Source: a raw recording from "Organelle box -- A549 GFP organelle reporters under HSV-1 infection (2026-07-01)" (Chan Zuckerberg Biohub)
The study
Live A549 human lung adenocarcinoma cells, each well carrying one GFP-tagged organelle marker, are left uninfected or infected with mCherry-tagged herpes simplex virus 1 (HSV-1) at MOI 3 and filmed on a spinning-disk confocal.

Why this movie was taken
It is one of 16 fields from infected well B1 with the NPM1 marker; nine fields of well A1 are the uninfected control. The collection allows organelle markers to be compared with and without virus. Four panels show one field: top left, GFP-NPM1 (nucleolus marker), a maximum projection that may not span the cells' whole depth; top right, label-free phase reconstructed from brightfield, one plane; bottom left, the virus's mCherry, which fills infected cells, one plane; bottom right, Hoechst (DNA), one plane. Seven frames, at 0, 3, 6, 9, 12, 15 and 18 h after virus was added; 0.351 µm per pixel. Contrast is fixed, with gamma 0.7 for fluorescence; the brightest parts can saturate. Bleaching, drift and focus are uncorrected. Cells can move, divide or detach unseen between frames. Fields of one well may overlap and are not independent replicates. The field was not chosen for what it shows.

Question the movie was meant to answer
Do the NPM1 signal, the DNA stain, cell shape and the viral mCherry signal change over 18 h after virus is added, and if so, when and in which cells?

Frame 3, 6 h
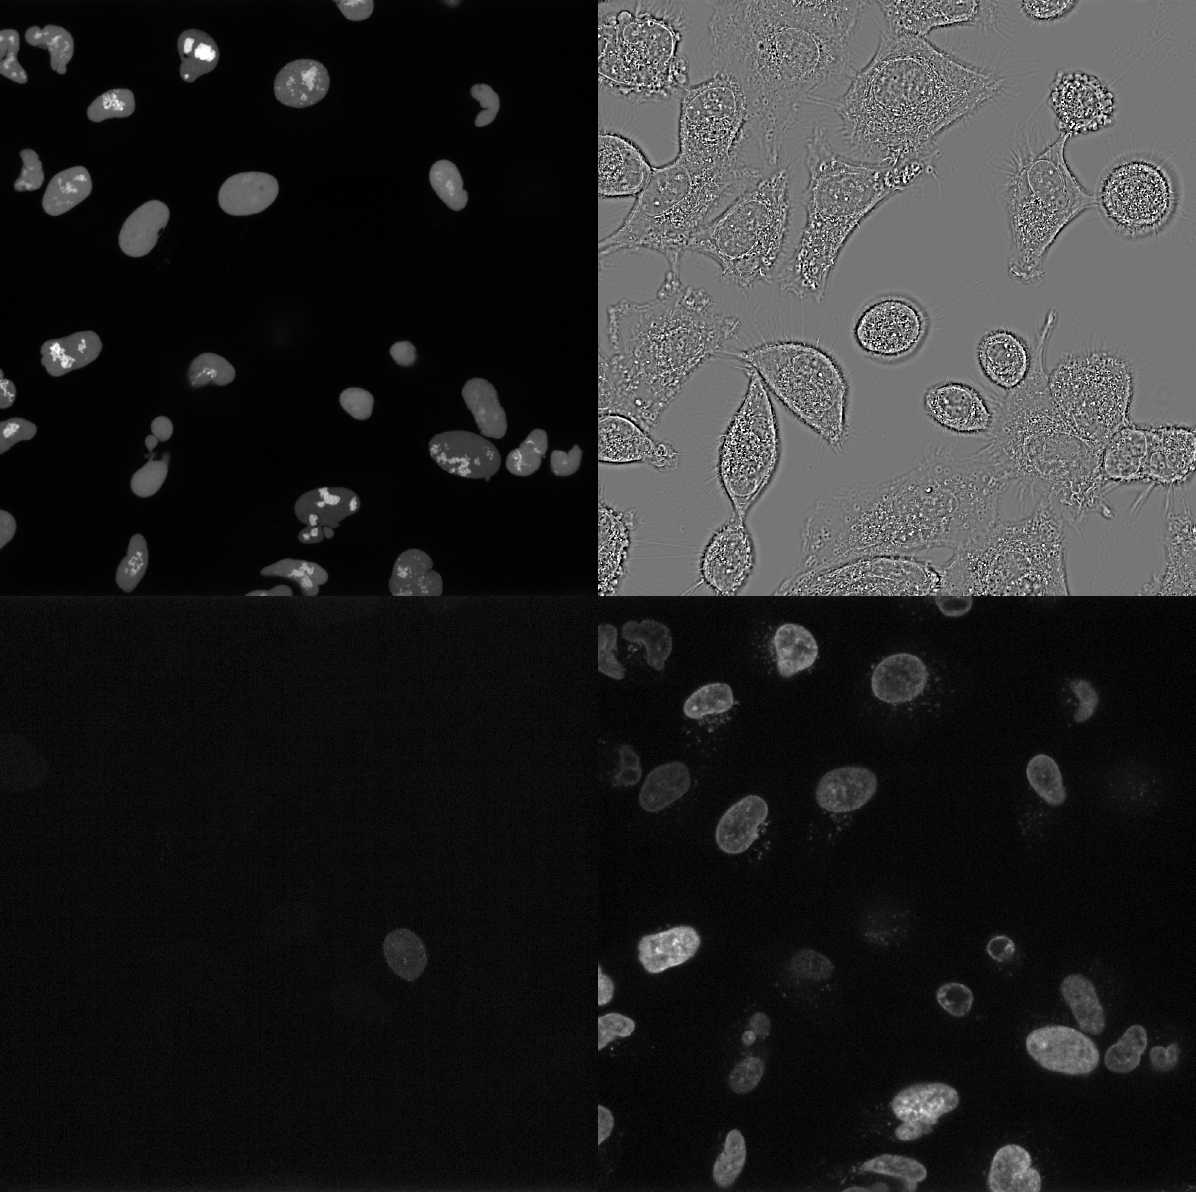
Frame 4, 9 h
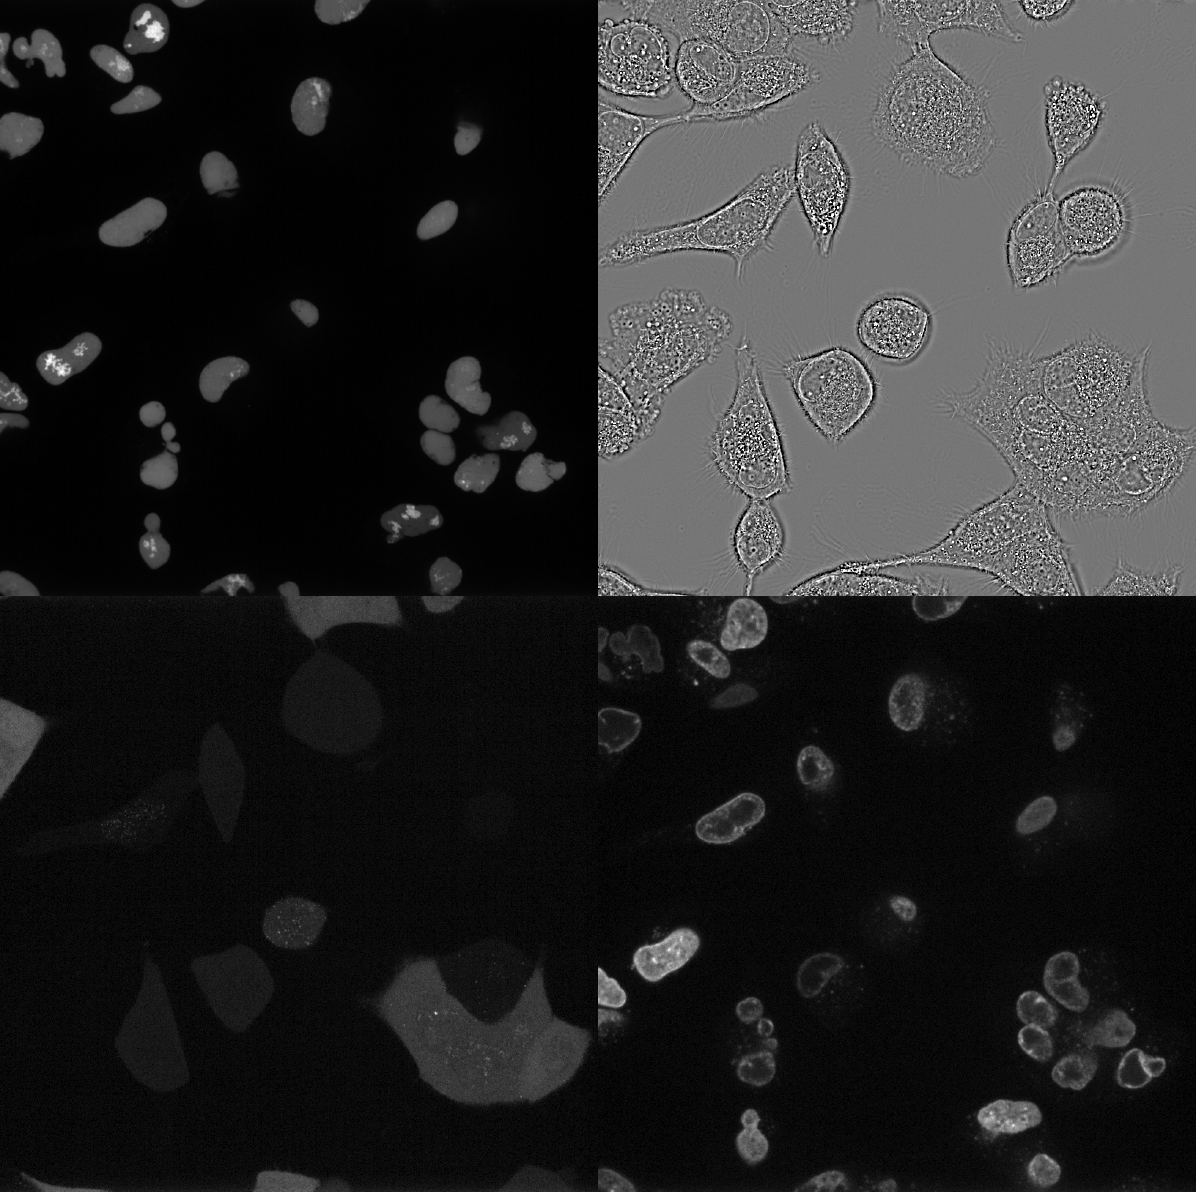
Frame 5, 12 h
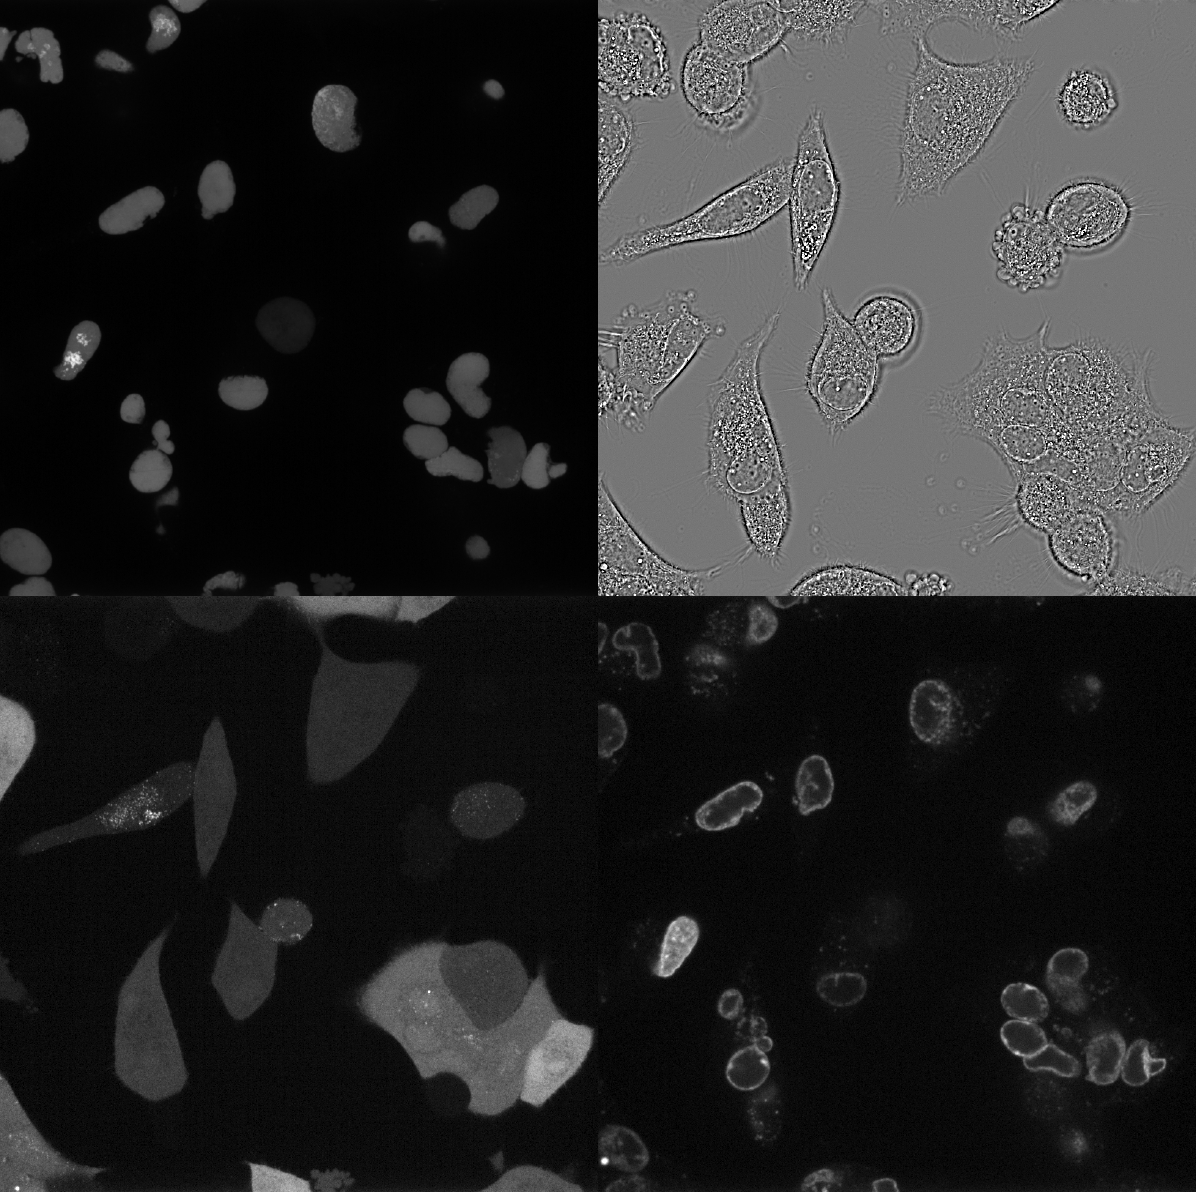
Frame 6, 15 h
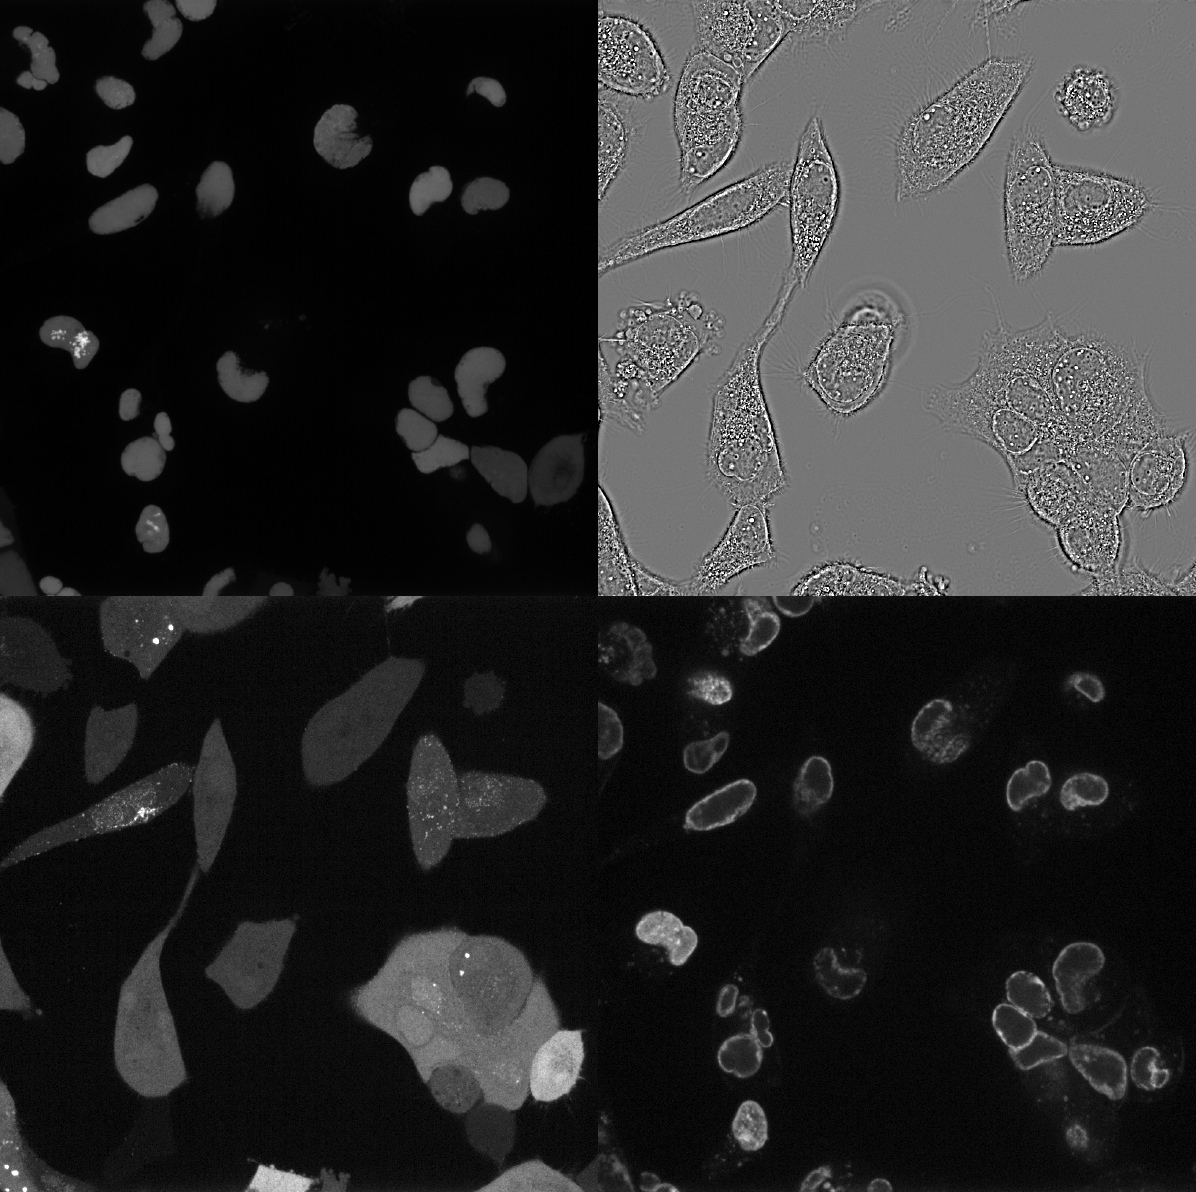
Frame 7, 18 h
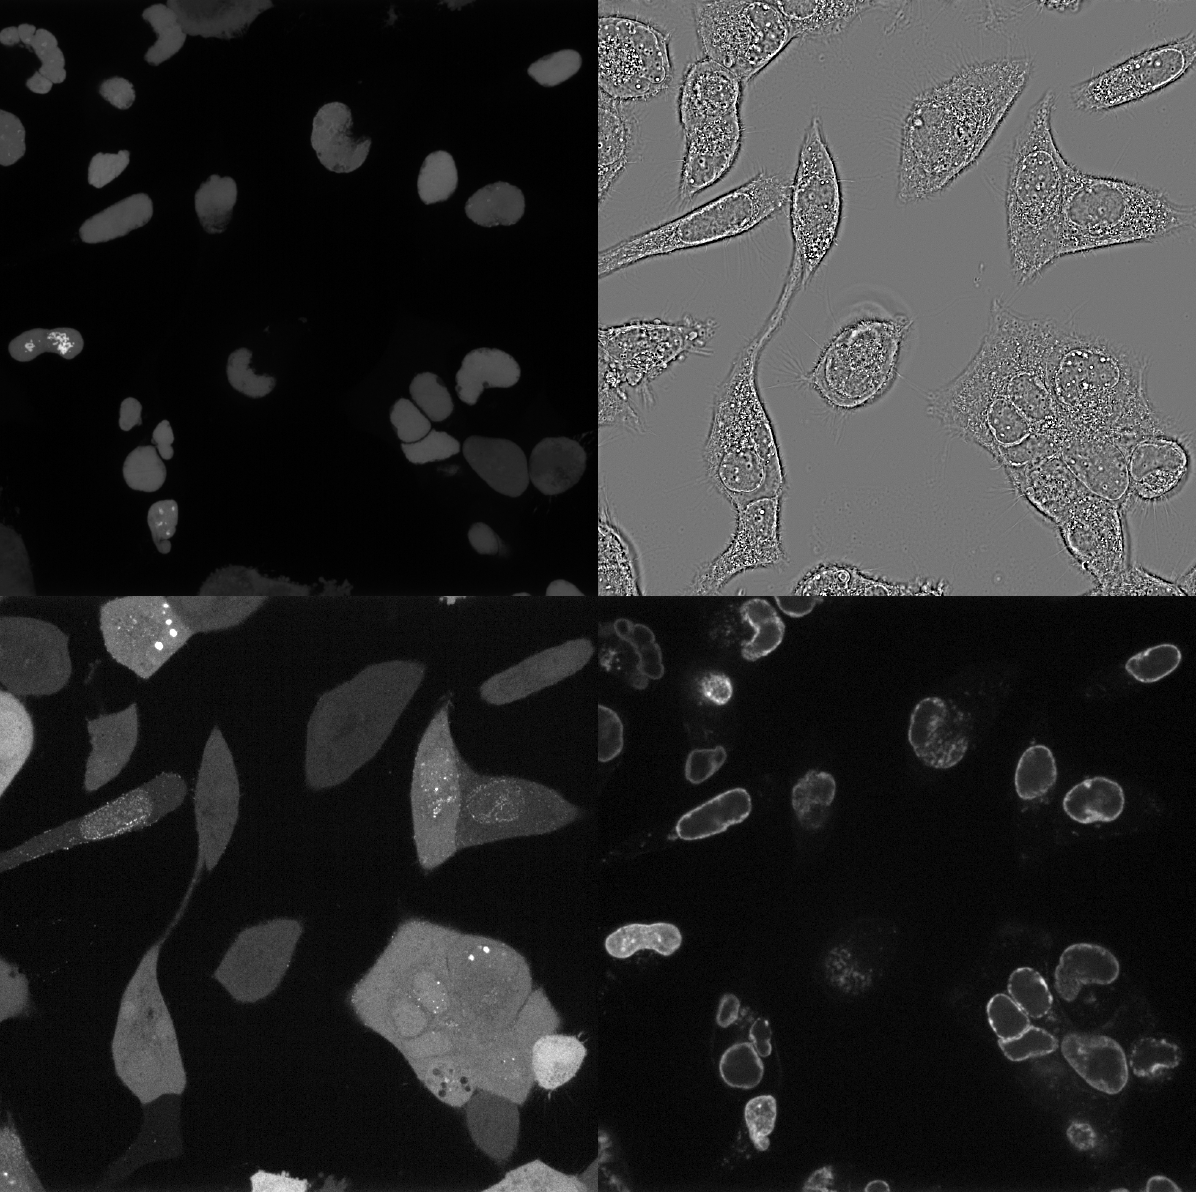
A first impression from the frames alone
Infected nuclei become deeply indented rather than simply swelling. Seen: the upper large cell's nucleus, whole early on, develops an NPM1-free notch by 15-18 h, and a cluster nucleus becomes kidney-shaped. The notes count a rise in indented or lobed nuclei here and in a second infected field but not in controls. Known: replication compartments usually round and enlarge nuclei, and HSV-1 loosens the lamina. Inference: a softened nucleus may be dented by an enlarged juxtanuclear compartment such as Golgi, microtubule centre or viral assembly membranes. HSV-1 is not generally described as forming the large single assembly compartment seen with cytomegalovirus, so this would be notable.

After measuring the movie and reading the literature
Some nuclei in herpes-infected wells become dented
In three fields of one herpes-infected well of lung cancer cells, 10 of 53 nuclei had a broad one-sided dent at 15 h against 3 of 72 in three fields of one uninfected well; indented nuclei late in this infection are already in print, and the cause was not tested.

What is untested comes first: no marker shows what occupies the notches, nothing measures stiffness, and there are no uninfected cells rounded to the same degree. The shape change is seen; its cause is not.

The upper cell's nucleus is convex until 6 h, then dents to 28% of its diameter by 18 h. The cluster nucleus goes from 6% to 26%, increasing from 9 h and from a faint dent at 0 h. In both, the DNA plane shows the same notch as the GFP projection, and phase shows granular cytoplasm inside it, so this is a bent outline and not NPM1-free nucleoplasm.

With labels hidden, 10 of 53 outlines in three infected fields at 15 h were kidney-shaped or notched, against 3 of 72 in three control fields; at 0 h, 0 of 60 and 2 of 48. I had seen the fields beforehand, so blinding was imperfect. Deep concavities in the DNA channel rose from 8% to 33% by 15 h in infected fields and were 13% and 8% in controls, but DNA solidity hardly changed. Controls began with more concave nuclei than infected fields, and the automatic one-sided count at 18 h alone was not significant. All this is one well against one well, with cells recurring between frames.

Notch contents were more granular than the opposite side in 34 of 39 infected observations and 15 of 20 control ones. The test is biased by nearby nuclear and cell edges, so deepening of an existing polarity is only an inference.

The tie to productive infection is weak. Nuclei retaining bright nucleolar NPM1, mostly mCherry-low, were irregular at least as often as the rest (9/23 vs 44/145), and one mCherry-negative cell is notched. Cells in the main field retract by 6 h while those in the control field viewed stay spread, so rounding is confounded with infection; 13 observations of isolated cells could not separate them.

Could the processing produce it? A maximum projection tends to fill notches, but a truncated stack can cut tilted nuclei into crescents. That may explain the mid-field nucleus and some small crescents; it does not readily explain the two named nuclei, where the single DNA plane agrees. Three-hour gaps hide rotation.

No paper accompanies the record. The nearest study opened, PMC7948757, already says late rounded HSV-1 cells often contain indented nuclei. Another reports softening, and one saw no dramatic change in nuclear morphology. What remains new is a control rate and time courses in A549.

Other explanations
1. Retraction and rounding alone, with no virus-specific weakening of the nucleus: about 30%. For: in the main field many cells have retracted by 6 h while those of control A_1_0 stay mostly spread; dents increase at 6-9 h; mCherry-negative or NPM1-retaining cells dent too. Against: the upper cell remains about 1160 µm2 with the deepest dent; footprint did not correlate with solidity (rho -0.01), but in only 13 observations of few cells. Needs rounded uninfected cells: not available.
2. Rotation, or a projection that omits part of a tilted nucleus: about 10% as main cause; likely for the mid-field nucleus and some small crescents whose Hoechst is out of focus. Against: GFP and Hoechst agree over consecutive frames in the two named nuclei.
3. A single cytomegalovirus-like assembly compartment fills the notch: about 6%. For: kidney shape around granular cytoplasm. Against: epithelial HSV-1 assembly is described as dispersed; controls show the same polarity; dents in mCherry-negative cells. Untested.
4. NPM1-excluding replication compartment, segmentation errors, merged nuclei or micronuclei: about 4% as main cause. They inflate automatic counts, but Hoechst and phase show cytoplasm in the named notches.
Saturation is not a cause: no GFP pixel reaches 254 at 12-18 h.

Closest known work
PMC7948757 (opened, passages read): nearest. Reporter HSV-1, with fibroblasts in the passages read; stage 4 cells 'are rounded up, show membrane blebbing ... and often contain nuclei with indentations'; endosomes, mitochondria and microtubules first gather around the Golgi. Same: indented nuclei late in infection. Left as new: only counts against controls, per-cell time courses and the side facing granular cytoplasm, in A549.
PMC12818678 (opened, passages): HSV-1 softens nuclei and lowers cytoskeletal pull; nuclear volume and height increase; no kidney shapes in the passages read.
PMC9262197 (opened, passages): vesicles concentrate beside the nucleus, but HSV-1 'does not dramatically affect the morphology of the nucleus'; partly contradicts this.
PMC11265375 (opened, passages): one centrosomal HSV-1 compartment in neuronal cells, dispersed sites in epithelial cells; word search found no kidney or indented nuclei.
PMC3447744 (abstract only): kidney-shaped nucleus around the assembly compartment in cytomegalovirus infection.
PMC13757682 (opened, word search only, no match).

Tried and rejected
- Hoechst rim stronger at notches: not found (median ratio 0.99).
- Cell footprint as driver: no correlation, 13 observations, underpowered.
- mCherry dose: weak trend only; NPM1-retaining nuclei irregular at least as often (9/23 vs 44/145).
- Automatic one-sided notch at 18 h alone: not significant (11/55 vs 10/82); the control count there includes division figures.
- Hoechst solidity: hardly changed, unlike Hoechst concavity depth.
- Replication compartment as the notch: rejected for the named nuclei.
- Swelling: median projected nuclear area fell by 6-9 h in the infected fields.
- A check also printed folder other4, which I had not opened through the tool; provenance unverified, excluded from all later counts.

